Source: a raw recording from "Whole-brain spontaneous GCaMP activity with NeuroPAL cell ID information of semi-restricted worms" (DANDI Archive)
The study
The authors image nearly all head neurons of young adult C. elegans in 3D, with no stimulus, in worms held semi-restricted in a microfluidic device. Cells are segmented and tracked with 3DeeCellTracker and identified from NeuroPAL colours in a separate image, to study how spontaneous activity is distributed over identified neurons.

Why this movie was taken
It is one of several such recordings, each from a different worm, and was not chosen for what it shows. The animal is 230928_03, NeuroPAL strain KDK92. Left panel: GCaMP in neuronal nuclei, brighter when calcium rises. Right panel: the same field in TagRFP-T, a calcium-insensitive reference for where nuclei are and how they move. Identity colours are not shown and no neuron is labelled. Each frame is a spinning-disk confocal maximum projection of 25 planes 1.5 µm apart, so depth is lost and nuclei can overlap. The clip has 200 frames over 119.2 s (about 0.6 s apart), raw frames 335-534 of 1646. Pixels are 0.32 µm. Contrast is fixed separately for each panel (gamma 0.7); motion and bleaching are not corrected. The picture may be rotated or mirrored.

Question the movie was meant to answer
Without a stimulus, which nuclei, if any, change in GCaMP brightness, when, and can such changes be told apart from movement using the red channel?

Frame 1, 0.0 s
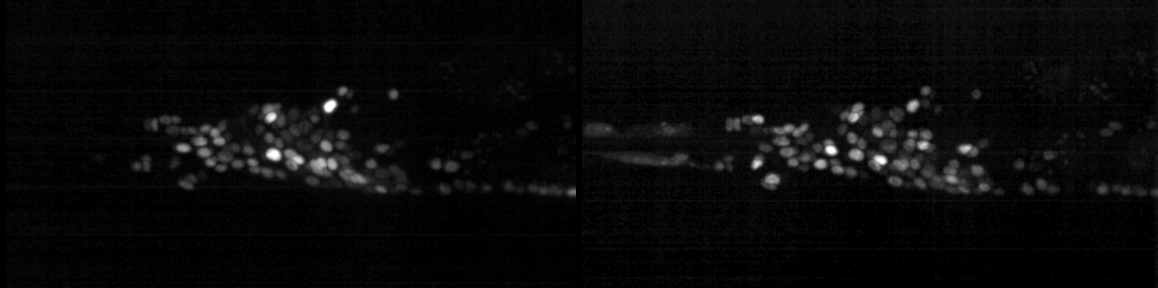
The head ganglia of a young adult *C. elegans* are packed around the pharynx, with the nose to the left and the ventral nerve cord trailing behind as a single file of nuclei, which marks the lower edge as ventral. From other work, most of these neurons signal with graded potentials, and depolarization opens voltage-gated calcium channels. Calcium spreads into the nucleus, where GCaMP reports it as a smoothed, slightly delayed record of activity. Also known from elsewhere, immobilized worms without a stimulus still cycle through coordinated network states in which neurons for forward and backward locomotion take turns being active. This recording asks whether such internally generated changes occur here, and in which cells.

At this moment signal is very uneven across cells. One nucleus at the dorsal rear of the ganglia and one in the ventral half far outshine their neighbours in GCaMP, with a third fairly bright nucleus in the anterior dorsal cluster, while many others are barely visible. In TagRFP-T those same nuclei are not similarly exceptional, and some of the strongest TagRFP-T nuclei are modest in GCaMP. That fits high calcium in a few neurons, but cell-to-cell differences in GCaMP expression could produce the same pattern, so only changes over time will identify activity.

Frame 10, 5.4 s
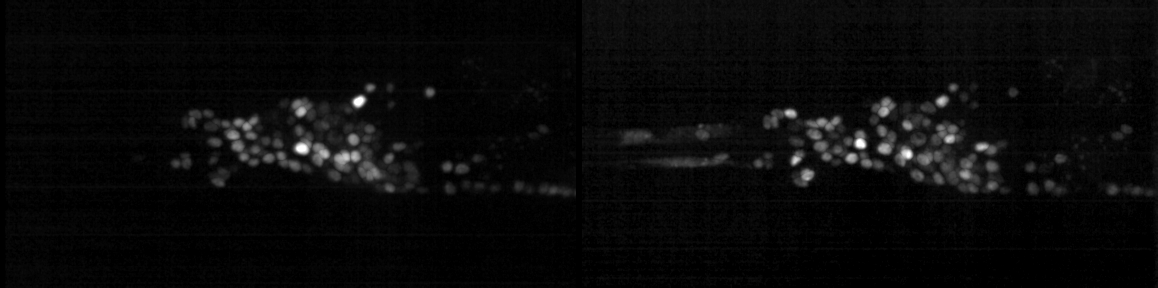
The worm is moving its own head while its two leading neurons hold steady and a few dimmer ones lose calcium. After a small back-and-forth over the first few seconds, the head ganglia slide rearward, nearly all of it after 3.6 s. The anterior ganglia travel roughly 9 to 10 µm, but the ventral cord nuclei only about 3 µm. The tissue is therefore being shortened lengthwise, not just carried along, probably because body-wall muscles contract against the device. TagRFP-T nuclei make the same shift, so it is movement, not neurons changing activity.

The two dominant neurons, dorsal rear and ventral, stay bright throughout. That fits sustained depolarization or simply high GCaMP expression, and saturated display could hide modest changes. The fairly bright anterior dorsal nucleus loses nearly a third of its GCaMP while its TagRFP-T falls only about 12%, and a lone nucleus in front of the anterior ganglion falls to under half with little red loss. Both began dimming before the retraction, so slow calcium decline is likelier than movement. No neuron clearly switches on, so nothing here links the retraction to a change in network state.

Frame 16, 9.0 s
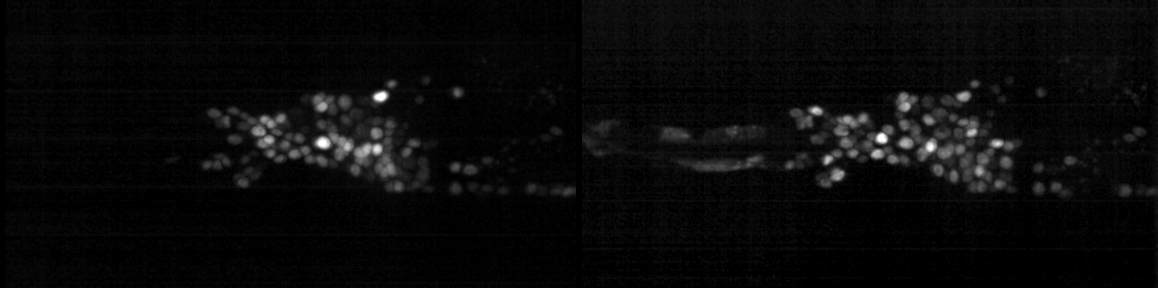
One neuron in the dorsal ganglia is gaining calcium, the first change here that movement does not easily explain. The nucleus just behind the fairly bright dorsal cluster is barely visible in GCaMP at first, then brightens step by step. Most of the rise comes while the head is nearly still, without an obvious matching gain in TagRFP-T, so slow depolarization is likely. The bright nucleus of that cluster keeps dimming slightly, strengthening the earlier hint of decline.

The worm then retracts its head abruptly, mostly within the last 0.6 s. Over the interval, tissue ahead of the ganglia moves back about 11 µm, the ganglia about 6 µm and the ventral cord about 2 µm. This gradient again indicates lengthwise shortening, probably by body-wall muscle. The calcium rise precedes the retraction, but one coincidence cannot establish a motor role. A ventral rear nucleus brightens only during the jump, so movement or overlap could explain it.

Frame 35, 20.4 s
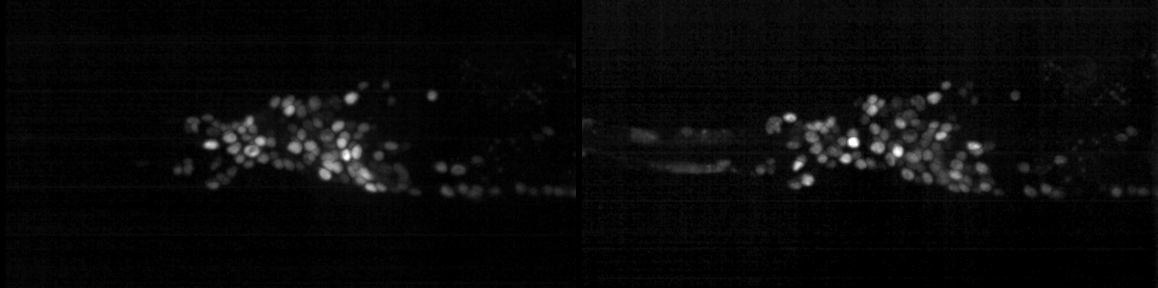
The head network is reorganizing: previously dominant neurons lose calcium as others gain it. The ventral neuron stays near its ceiling to about 12 s and is down to half by about 16 s; the dorsal rear neuron follows by about a second. The nucleus just behind the ventral neuron, strong in TagRFP-T, fades with them. Their TagRFP-T shows no comparable loss, so high expression alone cannot explain the earlier brightness; calcium was elevated and is now falling, probably through repolarization.

The gains come in order. A neuron at the rear ventral edge is already half-way up by 11.5 s, before the leaders have dropped far, and one ahead of it follows. A lone anterior neuron flares from 14.4 s and peaks near 16.8 s, while mid-rear neurons and a large ring-shaped anterior one climb more slowly. TagRFP-T gains are much smaller. The dorsal nucleus that was gaining calcium peaks near 15 s and weakens, supporting a transient.

The ganglia retract 4 to 8 µm more by 13.8 s, then extend 13 to 16 µm from 14.4 s, with only about 4 to 5 µm in the ventral cord. The exchange begins while the head is still short, which resembles known switches between backward and forward command states, but without cell identities that remains a guess.

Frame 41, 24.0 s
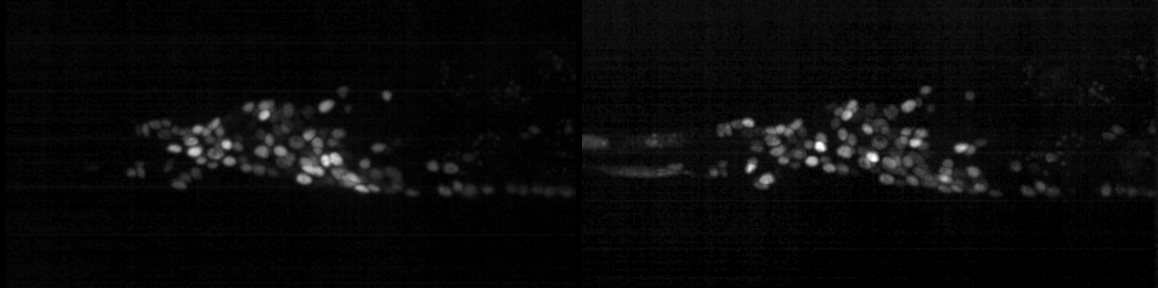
The head network is still passing calcium from cell to cell after the exchange. One neuron in the anterior cluster roughly doubles its GCaMP from about 21 s while its TagRFP-T stays flat, and is becoming the brightest there, so it is probably depolarizing. Around it the large ring-shaped neuron drops to about half with almost unchanged TagRFP-T, and the lone anterior neuron that flared at 16.8 s keeps fading, so both are probably repolarizing. In the ventral half of the ganglia, the brightest neuron eases down while its rear neighbour gains until the two are similarly bright, although these nuclei overlap in projection. A mid-rear neuron that had risen fades, and the dorsal rear and ventral former leaders lose more calcium with no recovery.

The worm keeps extending its head smoothly. The anterior tip advances about 13 µm and the dorsal rear neuron about 8 µm, while the ventral cord barely moves, and TagRFP-T nuclei follow. This lengthening probably reflects muscle relaxation or renewed forward thrust. The state opposite to the early one outlasts the start of extension, but its members change, and motor identity remains unproven.

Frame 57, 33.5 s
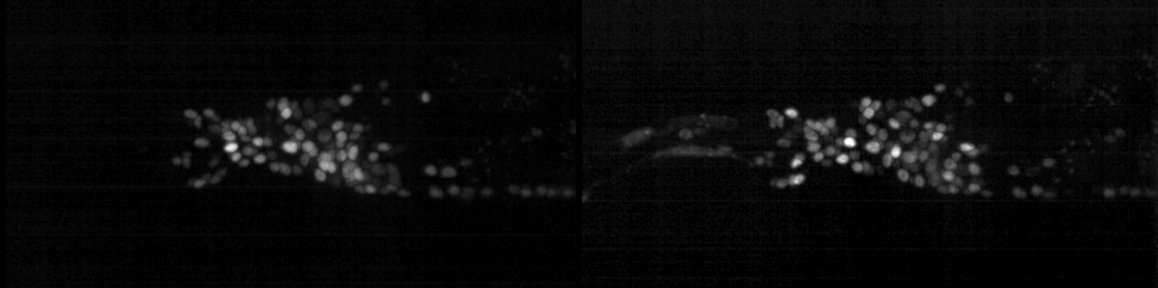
The anterior-led state passes its peak here, and by the end the central neuron, the early ventral-half leader, is coming back. The anterior cluster neuron keeps gaining calcium to about 28.8 s and then eases only a little. The head moves only about 3 µm up to then and TagRFP-T shows no matching gain, so sustained depolarization is likely. The large ring-shaped neuron behind it fades to a low level. The ventral-edge neuron that rose first in the exchange falls steadily from 24 s, and other ventral neurons weaken from about 30 s, before the retraction, although overlap makes their final dimming less certain.

Between 31.7 and 33.5 s the anterior ganglion retracts about 13 µm, the dorsal ganglion about 9 µm and the ventral cord about 4 to 5 µm. Tissue ahead bows into an arch, so the head probably shortens and bends through muscle contraction while the body slides back a little. During this retraction the central neuron more than doubles its GCaMP, while its TagRFP-T changes by only about a tenth, so renewed depolarization is likely. The dorsal rear neuron does not yet regain its early dominance, so the two former leaders do not return together.

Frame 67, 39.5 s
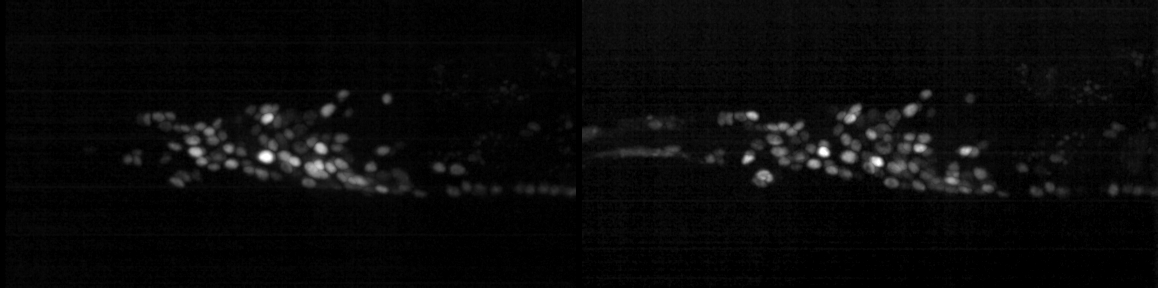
The central neuron is regaining its early dominance, while the anterior neuron that had led its cluster is losing calcium. The central neuron brightens step by step and by about 36.5 s outshines every other cell, staying at the top of the display range to 39.5 s. Its rise continues through stillness and movement without a comparable TagRFP-T gain, so sustained depolarization is likely. The neuron just behind it, strong in TagRFP-T, doubles its GCaMP with nearly steady TagRFP-T, about a second later; this pair also faded together in the early exchange. A mid-rear neuron and a ventral one beneath it roughly double, mostly after 36.5 s. The anterior neuron fades gradually, probably through repolarization. The dorsal rear neuron is only beginning to rise at the end.

The worm re-extends its head: the anterior ganglion advances about 11 to 12 µm, the central neuron 8 µm and the dorsal rear neuron about 6 µm, while anterior ventral cord nuclei slip back about 2 to 4 µm. The head therefore lengthens while tissue behind it slides the other way, and the flattening arch ahead suggests unbending too. The central rise precedes most of the extension, but whether it drives movement remains unknown.

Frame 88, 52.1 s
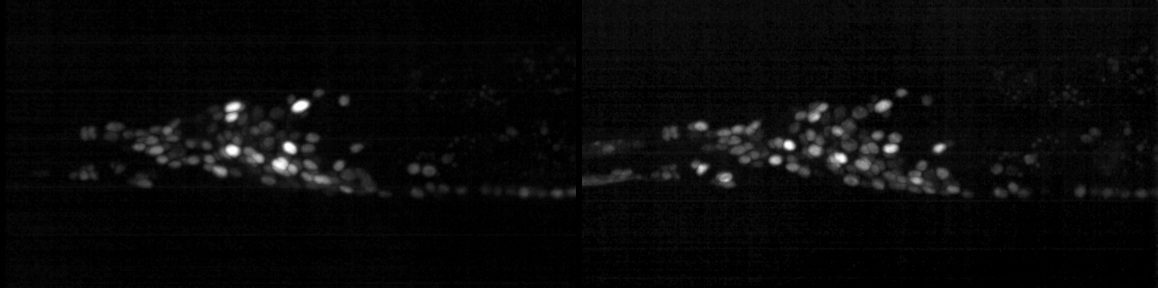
The dorsal rear neuron is regaining its calcium, so both early leaders are active again, about 11 s apart. Its GCaMP climbs from about 40 s, reaches half near 45 s and rivals the central neuron by 47.9 s, far exceeding its TagRFP-T change, so renewed depolarization is likely. The central neuron stays high. The mid-rear neuron also keeps rising, mostly by 43.7 s, and the ventral neuron beneath it gains steadily, with much less change in TagRFP-T. The early pattern therefore largely returns, with these two added, rather than a new state forming.

In the dorsal cluster, the brightest neuron peaks near 45 s and eases down, while its upper neighbour more than triples its GCaMP from about 49 to 52.1 s. The neighbour's TagRFP-T falls slightly, so overlap does not explain that flare.

The head only shuttles a few micrometres until 50.3 s, then advances abruptly: the anterior ganglion about 13 µm, the dorsal rear neuron about 11 µm. The ventral cord now moves forward too, roughly 8 to 9 µm, so the worm mostly slides forward, with a little lengthening. The dorsal rear rise precedes this advance, further weakening any simple link to retraction.

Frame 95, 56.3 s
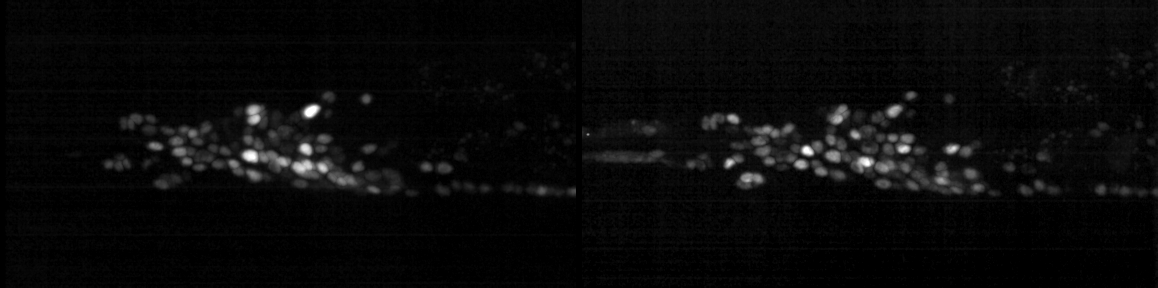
The dorsal rear neuron stays strongly depolarized while several co-active neurons lose GCaMP, so the state is already being pared back. In the dorsal cluster, the upper neuron that flared at 52.1 s fades from 52.7 s, while the head is still finishing its advance; its TagRFP-T hardly changes, so this was a brief calcium transient. Its lower neighbour weakens only slightly. The mid-rear neuron and the ventral one beneath it also decline, but their TagRFP-T drops too, in the mid-rear cell by a similar fraction, so part or all of that may be movement and changing overlap. The central neuron remains high. A small neuron between the dorsal cluster and the central neuron starts to brighten from about 55 s, with little TagRFP-T change.

The worm advances about 4 to 5 µm more by 52.7 s, then reverses. By 56.3 s the anterior tip has retreated about 14 µm and the dorsal rear neuron and ventral cord about 8 to 9 µm each, so the body probably slides back while the front shortens. The dorsal rear neuron thus stays bright through both directions, arguing against a simple link to either.

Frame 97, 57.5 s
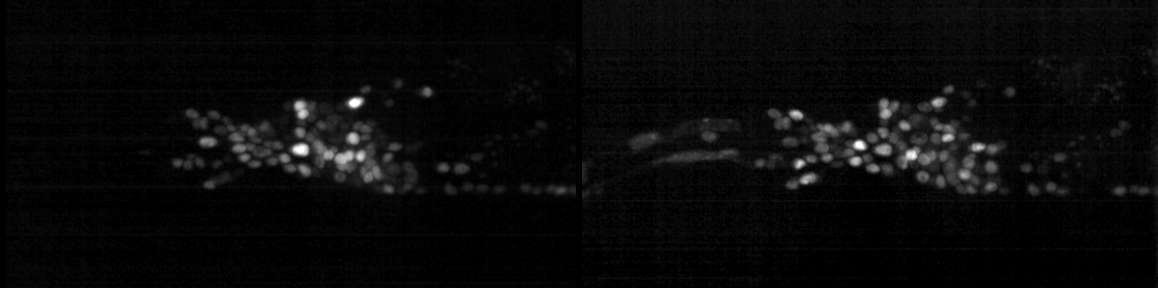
The worm retracts its head hard while its leading neurons hold, but one small neuron gains calcium with the movement. The backward movement already under way accelerates, with the second 0.6 s step about twice the first. Over 1.2 s the anterior tip moves back about 20 µm, the central neuron about 16 µm, the dorsal rear neuron about 14 µm, and the nuclei just behind the ganglia only 4 to 6 µm. TagRFP-T follows. This steep gradient means the head is mostly shortening, probably through body-wall muscle contraction: ventral ganglion nuclei crowd together and the tissue ahead bows.

The central and dorsal rear neurons stay highly active by GCaMP, while the mid-rear neuron continues its decline. The small neuron between the dorsal cluster and the central neuron gains nearly half again in GCaMP over these two steps, with constant TagRFP-T, continuing a rise that began just before. It is the one cell whose calcium clearly climbs as the retraction speeds up, and nuclear GCaMP may lag such a fast movement. Whether it helps drive the retraction or reports it cannot be told from one event.

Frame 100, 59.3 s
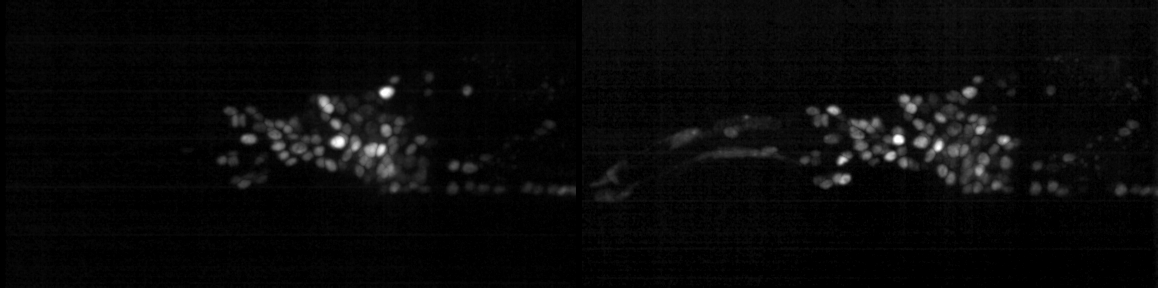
The worm is finishing its head retraction, and one small neuron keeps gaining calcium as it does. The central neuron moves back about 7 µm in the first 0.6 s, then only about 2 µm per step. Overall the anterior ganglion retreats about 12 µm and the dorsal rear neuron about 10 µm, while the ventral cord hardly moves, and TagRFP-T nuclei follow. The dorsal rear neuron also rises about 3 µm away from the nearly stationary cord, so the ganglia deepen as they shorten. This fits tissue being squeezed lengthwise by muscle contraction, though bending or rolling could contribute.

The central and dorsal rear neurons stay dominant as movement slows, although saturated display could hide modest changes. The small neuron between the dorsal cluster and the central neuron rises by about a quarter more with steady TagRFP-T, even as the head slows, so its depolarization probably outlasts the fast movement. The mid-rear neuron loses about a third of its GCaMP with a smaller TagRFP-T loss, continuing a decline that began before the retraction. One ventral rear nucleus brightens modestly against its neighbours, but crowding makes overlap as likely as a calcium rise.

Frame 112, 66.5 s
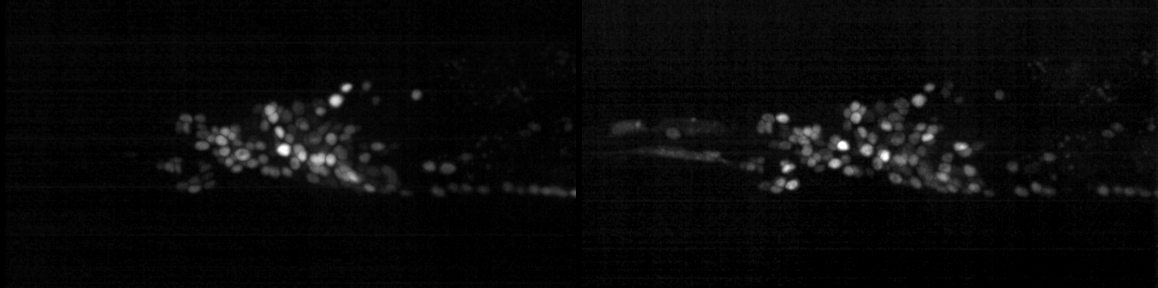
The dorsal rear neuron is losing part of its calcium while the smaller neuron directly behind it becomes active. The smaller neuron is dim at 59.3 s, then brightens stepwise to about three times its starting level by 64 to 65 s, though it stays below its partner. Its TagRFP-T rises only about a third, so a depolarization-driven rise is likely. The dorsal rear neuron falls by about a quarter while the head is almost still and its TagRFP-T is steady, so partial repolarization is likely.

The small neuron between the dorsal cluster and the central neuron continues the rise it began with the retraction, peaks at about 64 s with the head fully shortened, then falls by about a quarter as the head extends. Its TagRFP-T stays nearly flat. The mid-rear neuron keeps fading, and the central neuron stays high.

The worm retracts about 6 to 7 µm further by 62.9 s and pauses. It then lunges forward after 65.3 s: the whole ganglia move about 22 µm in 1.2 s and the nuclei just behind them about 9 µm, so the head lengthens while the body slides forward. The calcium exchange starts well before this advance, but a causal link remains a guess.

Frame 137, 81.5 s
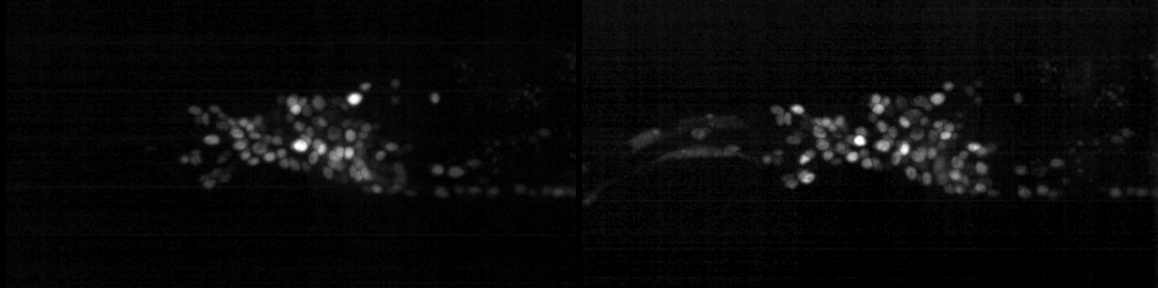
The dorsal rear neuron has regained its calcium lead, so its dip by 66.5 s was brief. Its GCaMP climbs by 68.9 s and stays very high to 81.5 s, while its smaller partner behind fades over the first 5 s and remains dim. TagRFP-T shows no comparable exchange, so renewed depolarization in one cell and repolarization in the other are likely.

The neuron between the dorsal cluster and the central neuron also loses calcium early. The mid-rear neuron reverses its decline, is bright from about 68.9 to 76.7 s, then dims. Several ventral neurons weaken late too, though there reduced crowding may contribute. The central neuron stays high.

The anterior ganglion advances about 12 to 14 µm by 68.9 s, shuttles back and forth, then retracts about 17 µm after 76.7 s while the cord barely moves. The mid-rear loss coincides with this last shortening, but it stayed bright through the smaller retraction near 74 s, so a direct motor link is doubtful. The neuron between the dorsal cluster and the central one does not rise with either retraction, so its earlier rise was not a fixed response to shortening.

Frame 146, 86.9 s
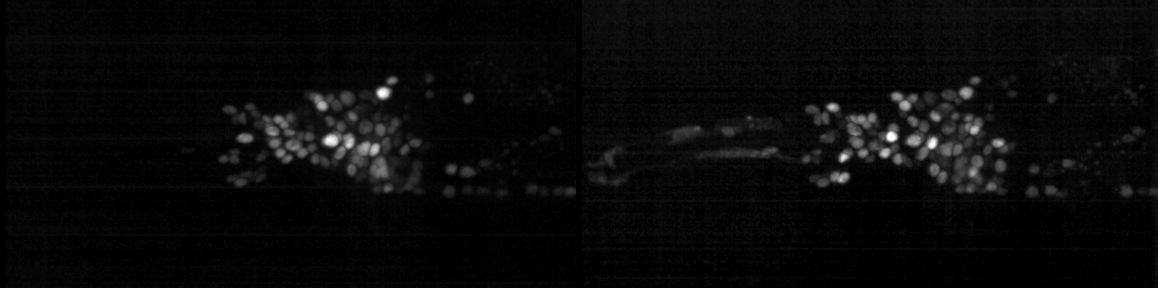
The head network holds its state while the worm keeps shortening its head. The central and dorsal rear neurons stay far brighter than the rest, so both are probably still strongly depolarized, although near-saturated display could hide modest changes. The mid-rear neuron eases down a little further, mostly by 83.3 s, continuing its repolarization. Its smaller change afterwards gives no sign of a new response to movement.

The worm retracts about 4 to 5 µm, recovers about 3 µm by 83.9 s, then retracts faster after 85.1 s. Overall, the anterior ganglion moves back about 11 µm and the central and dorsal rear neurons about 9 to 10 µm, but the ventral cord only about 3 µm, which again suggests compression by muscle rather than sliding.

A neuron just behind the central one looks brighter late, but its TagRFP-T also strengthens, so depth or overlap is a sufficient explanation. The small partner behind the dorsal rear neuron gains slightly at the end, too little to call renewed activity.

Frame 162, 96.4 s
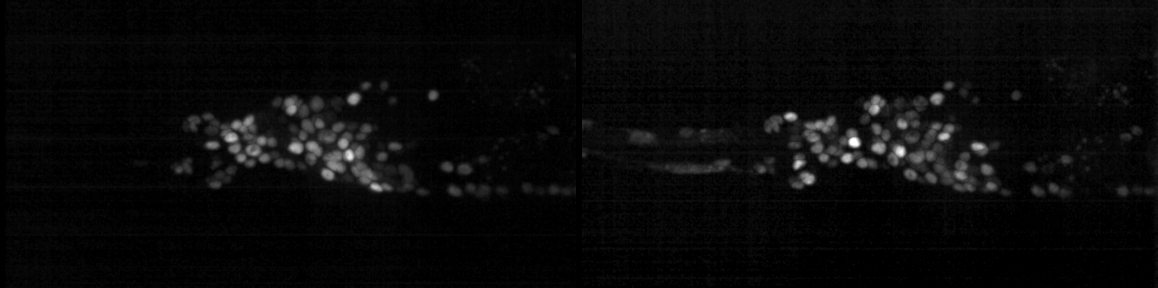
The head network is switching state again, in much the same order as near 12 s. The neuron at the rear ventral edge of the ganglia starts rising at about 88 s and is clearly bright by 91.6 s, with the one ahead of it following. The dorsal rear and then the central neuron fade stepwise after that, each reaching half by about 94 to 95 s, and the strongly TagRFP-T neuron behind the central one fades with them. Much of the loss falls while the ganglia are almost still, and TagRFP-T shows no comparable dimming, so repolarization is likely.

Dorsal members of the anterior cluster strengthen by 91 to 94.6 s. Mid-rear neurons begin rising after 93 s, and a ventral-half neuron flares only by 96.4 s, during movement, so overlap may contribute.

The ganglia and the ventral cord first slide forward together, about 5 to 7 µm by 91.6 s. The cord and nearby nuclei then slip back 4 to 6 µm while the ganglia stay put, and after 94.6 s the ganglia advance 4 to 7 µm alone. The head thus lengthens through opposite movements at its two ends. The repeated order suggests a recurring network transition, although cell identities remain unknown.

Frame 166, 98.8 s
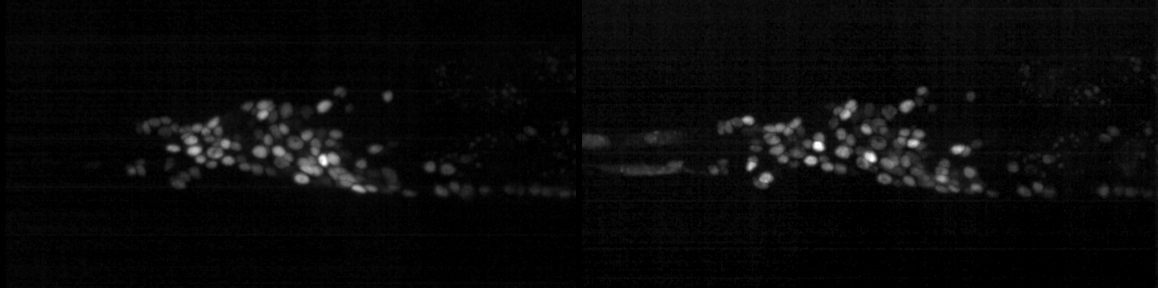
The new network state is consolidating: the ventral-half neuron that first flared at 96.4 s leads, and an anterior neuron is starting up. The ventral-half GCaMP climbs over the next two or three frames and stays near the top of the display range to 98.8 s, without a TagRFP-T gain. Sustained depolarization is therefore likely, and overlap alone no longer seems enough to explain the flare. The neuron just behind it and an elongated group just below strengthen more modestly, although crowding leaves those gains less certain. In the anterior cluster, the same neuron that led near 29 s nearly doubles its GCaMP with flat TagRFP-T. The central neuron loses about a quarter more of its signal and the dorsal rear neuron somewhat less, consistent with continued repolarization.

The worm extends its head throughout: the anterior tip advances about 13 µm, the dorsal rear neuron about 10 µm, and the ventral cord about 5 µm. The head is thus lengthening while the body slides forward too. The loss of central and dorsal rear activity began before this stronger advance, as it did before the extension from 14.4 s, but two occasions cannot establish a motor role.

